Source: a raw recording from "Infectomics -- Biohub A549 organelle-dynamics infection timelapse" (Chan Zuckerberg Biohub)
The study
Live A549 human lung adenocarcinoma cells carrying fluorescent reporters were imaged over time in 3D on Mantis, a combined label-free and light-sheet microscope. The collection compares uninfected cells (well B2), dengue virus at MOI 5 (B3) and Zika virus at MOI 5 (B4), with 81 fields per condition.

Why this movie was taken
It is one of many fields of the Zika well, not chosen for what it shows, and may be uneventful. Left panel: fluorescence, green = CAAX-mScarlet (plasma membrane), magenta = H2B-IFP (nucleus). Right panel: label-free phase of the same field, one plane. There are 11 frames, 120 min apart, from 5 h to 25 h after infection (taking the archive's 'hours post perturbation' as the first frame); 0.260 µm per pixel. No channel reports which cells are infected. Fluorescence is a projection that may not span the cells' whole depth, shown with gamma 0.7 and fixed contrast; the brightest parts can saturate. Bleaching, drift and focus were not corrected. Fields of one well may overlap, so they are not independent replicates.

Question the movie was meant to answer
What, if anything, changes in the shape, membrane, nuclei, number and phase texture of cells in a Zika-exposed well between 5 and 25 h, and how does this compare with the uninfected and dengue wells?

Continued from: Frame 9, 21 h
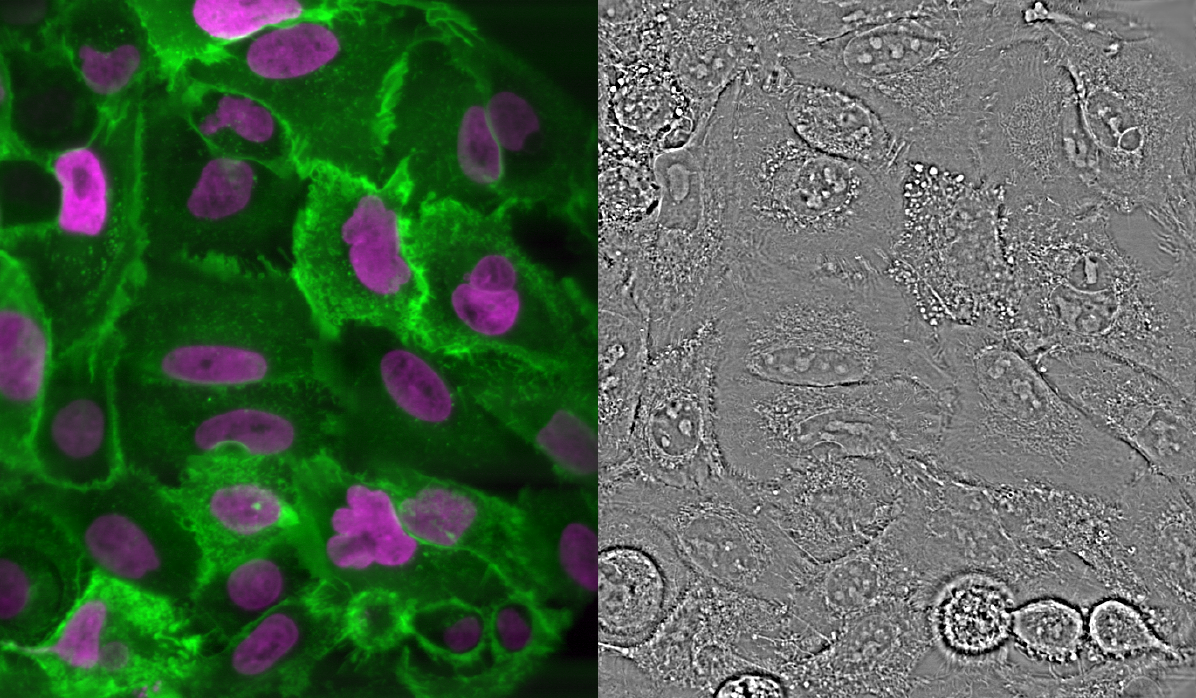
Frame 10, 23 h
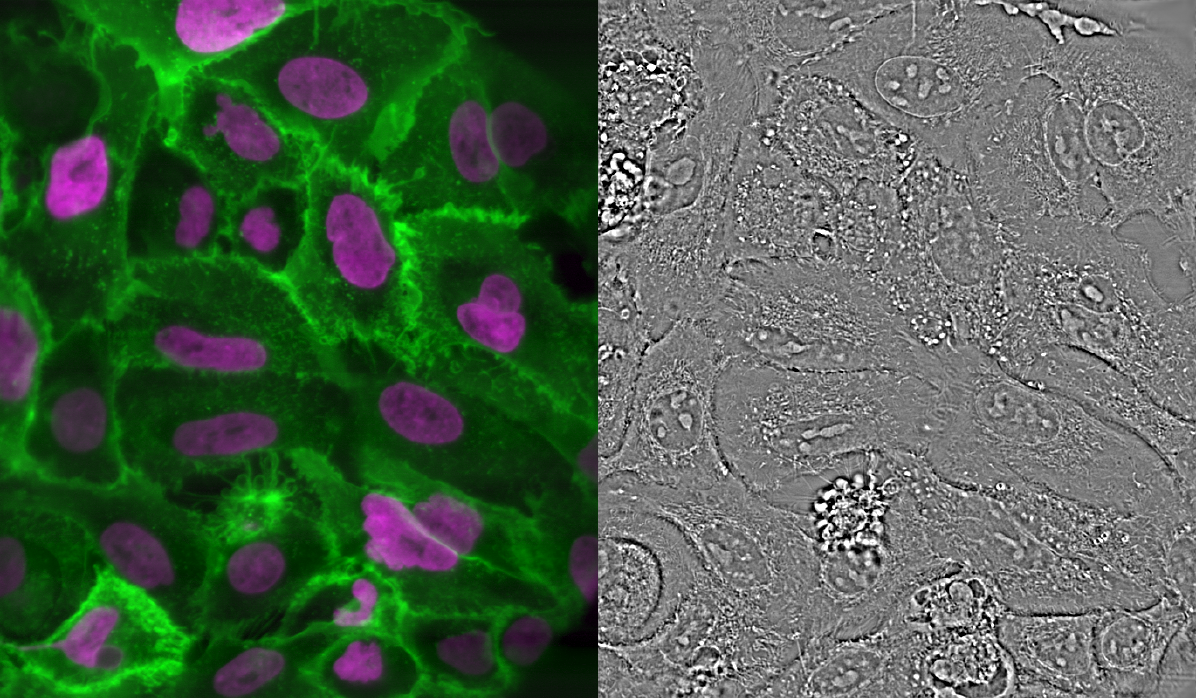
Two cells are probably dying, in the most abrupt collapses so far. The spread cell that was denting its neighbour's nucleus at 21 h has contracted into a heap of refractile blebs, with CAAX membrane radiating from it as looped fibres. This strongly suggests apoptosis, although its chromatin is barely visible, perhaps because it lies above the projection. The neighbour's nucleus is smooth again, supporting compression as the cause of the dent. At the upper-left edge, a coarsely granular, weakly labelled cell that still showed a nucleus at 21 h is now a mass of highly refractile globules.

Division continues alongside. In the upper central sheet, two adjoining cells with small, notched nuclei occupy the place of one, most simply newborn daughters. The lower pair from 21 h has flattened, confirming likely mitotic exit. Beside it, the clumped-H2B sphere has probably become two granular cells with dense, misshapen nuclei, which favours delayed, faulty mitosis, though their survival is uncertain.

The blebbing cell's droplets and ring-like membrane profiles have diminished and its nucleus has smoothed, so its stress is fluctuating again. The larger faulty-division daughter keeps two nuclei, the smaller with a clear nucleolus. Two collapses amid continued division are not field-wide cytopathy or evidence of Zika-induced killing.

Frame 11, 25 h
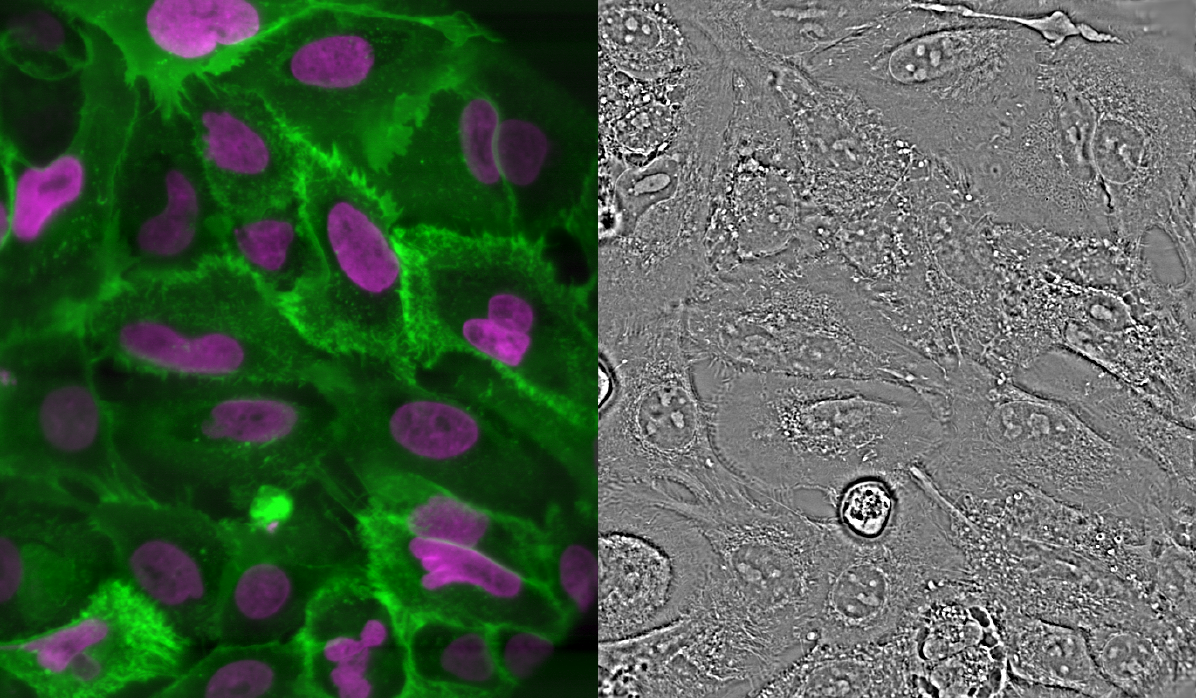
The cell that collapsed in the central sheet at 23 h has almost completed its death: its blebbed heap and looped fibres have condensed into one small, smooth, refractile sphere with intense CAAX-mScarlet and a speck of H2B. Such shrinkage fits apoptosis, and spread neighbours now occupy its footprint, so the sheet stays largely closed. At the left edge, a large nucleus has given way to a refractile rim and H2B specks, either another death or a cell rounding and leaving the field.

The upper-sheet daughters have flattened with larger, dimmer nuclei, as expected of chromatin decondensing after mitosis. Near the bottom, the two granular cells now look like one vacuolated body with several rounded H2B masses. Failed cytokinesis with multinucleation, or apoptotic fragmentation, could explain this. The petalled nucleus has stretched into a ridged wedge, still intact, and the larger faulty-division daughter still holds two nuclei.

By 25 h, this field shows faulty divisions and isolated probable deaths within a viable sheet. Linking these to Zika requires infection status and rates from the uninfected and dengue wells.

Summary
These A549 cells form an adherent sheet whose actin-driven spreading, contacts and divisions kept it largely closed despite local damage. At 5 h, a central group had compact, lobed nuclei and granular cytoplasm beside gaps; by 15 h, neighbours had spread over most of the space. One pair, joined by a continuous H2B strand from 7 to 15 h, probably arose from faulty chromosome segregation. The strand had probably broken by 17 h, the small daughter contracted and blebbed, and by 21 h her nucleus lay beside her sister's in continuous-looking cytoplasm, most simply refusion into a binucleate cell. A blebbing cell alternated between granular and smoother states without evident death. The cell cycle ran throughout: probable daughters appeared at the lower left at 11 and 13 h, and further pairs at 19, 21 and 23 h. Two cells collapsed into refractile globules at 23 h, and one was a condensed sphere by 25 h, probably apoptosis. Another left a vacuolated body with several H2B masses, through failed cytokinesis or death. Most nuclei remained smooth. Zika's known ER replication could stress cells, but infection was not visible here.

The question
The movie answers the question partly. Shape, membrane and phase texture changed strongly in individual cells: lobed nuclei from 5 h on, blebs and ring-like membrane at 7–11 and 19–21 h, coarse granularity most marked from 19 h, and probable deaths at 23–25 h. The sheet persisted, with about 27 nuclei in view at 5 h and 28 at 25 h; because cells moved through the field and divided, this does not measure growth or survival. No clear field-wide cytopathic change developed, and infected cells are unidentified.

A limited comparison is possible. Three uninfected fields also show lobed or waisted nuclei at 5 h and continued division, and in one a chromatin bridge is still present at 25 h, so none of these needs Zika. None of the three shows a blebbed, refractile collapse like those here. One dengue field and a second Zika field do, several by 25 h, and that Zika field also holds coarsely vacuolated cells. Late collapse may therefore follow virus exposure, but a few fields of unequal density give no rates. In other work, wild-type A549 cells kept their confluency for six days after low-dose Zika infection (PMC7349056), so sparse death by 25 h would not be surprising.

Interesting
1. The petalled nucleus repeatedly opened and compacted from about 9 to 25 h without fragmenting. A weak lamina or misassembled envelope under cytoskeletal force could explain this. I am fairly confident of the persistence and unsure of the cause. Lamin and microtubule imaging, with nocodazole or actin inhibition, would test it.

2. The larger faulty-division daughter gained a second nucleus by 21 h, with its own outline and a nucleolus in phase, still present at 25 h, as her small sister vanished as a separate cell. A chromatin bridge lasting at least eight hours may have kept abscission incomplete until the sisters merged; failure of the abscission checkpoint is known to give binucleate cells (PMC5192180). Refusion is favoured because no membrane surrounds the second nucleus, but overlap is not excluded. Resolved 3D stacks at 5–10 min intervals, with lamin and midbody markers, would settle it. Zika raises mitotic errors in neural progenitors (PMC5180086), but the uninfected A549 bridge shows that such errors also occur without virus.

3. At the upper left, coarse, droplet-filled cells from 17 h border a strongly H2B-labelled nucleus, which is squared at 21 h and indented at 25 h. Their CAAX-poor spaces contain their own faint nuclei, so these are weakly labelled or out-of-plane neighbours denting the nucleus, rather than single large vacuoles. One collapses by 23 h. Zika causes ER-derived vacuolation in human myoblasts (PMC7508361), but lipid droplets or stress also fit. Confidence in the cause is low. An ER reporter, a lipid dye and viral envelope or NS3 staining, compared across all three wells, would test this.

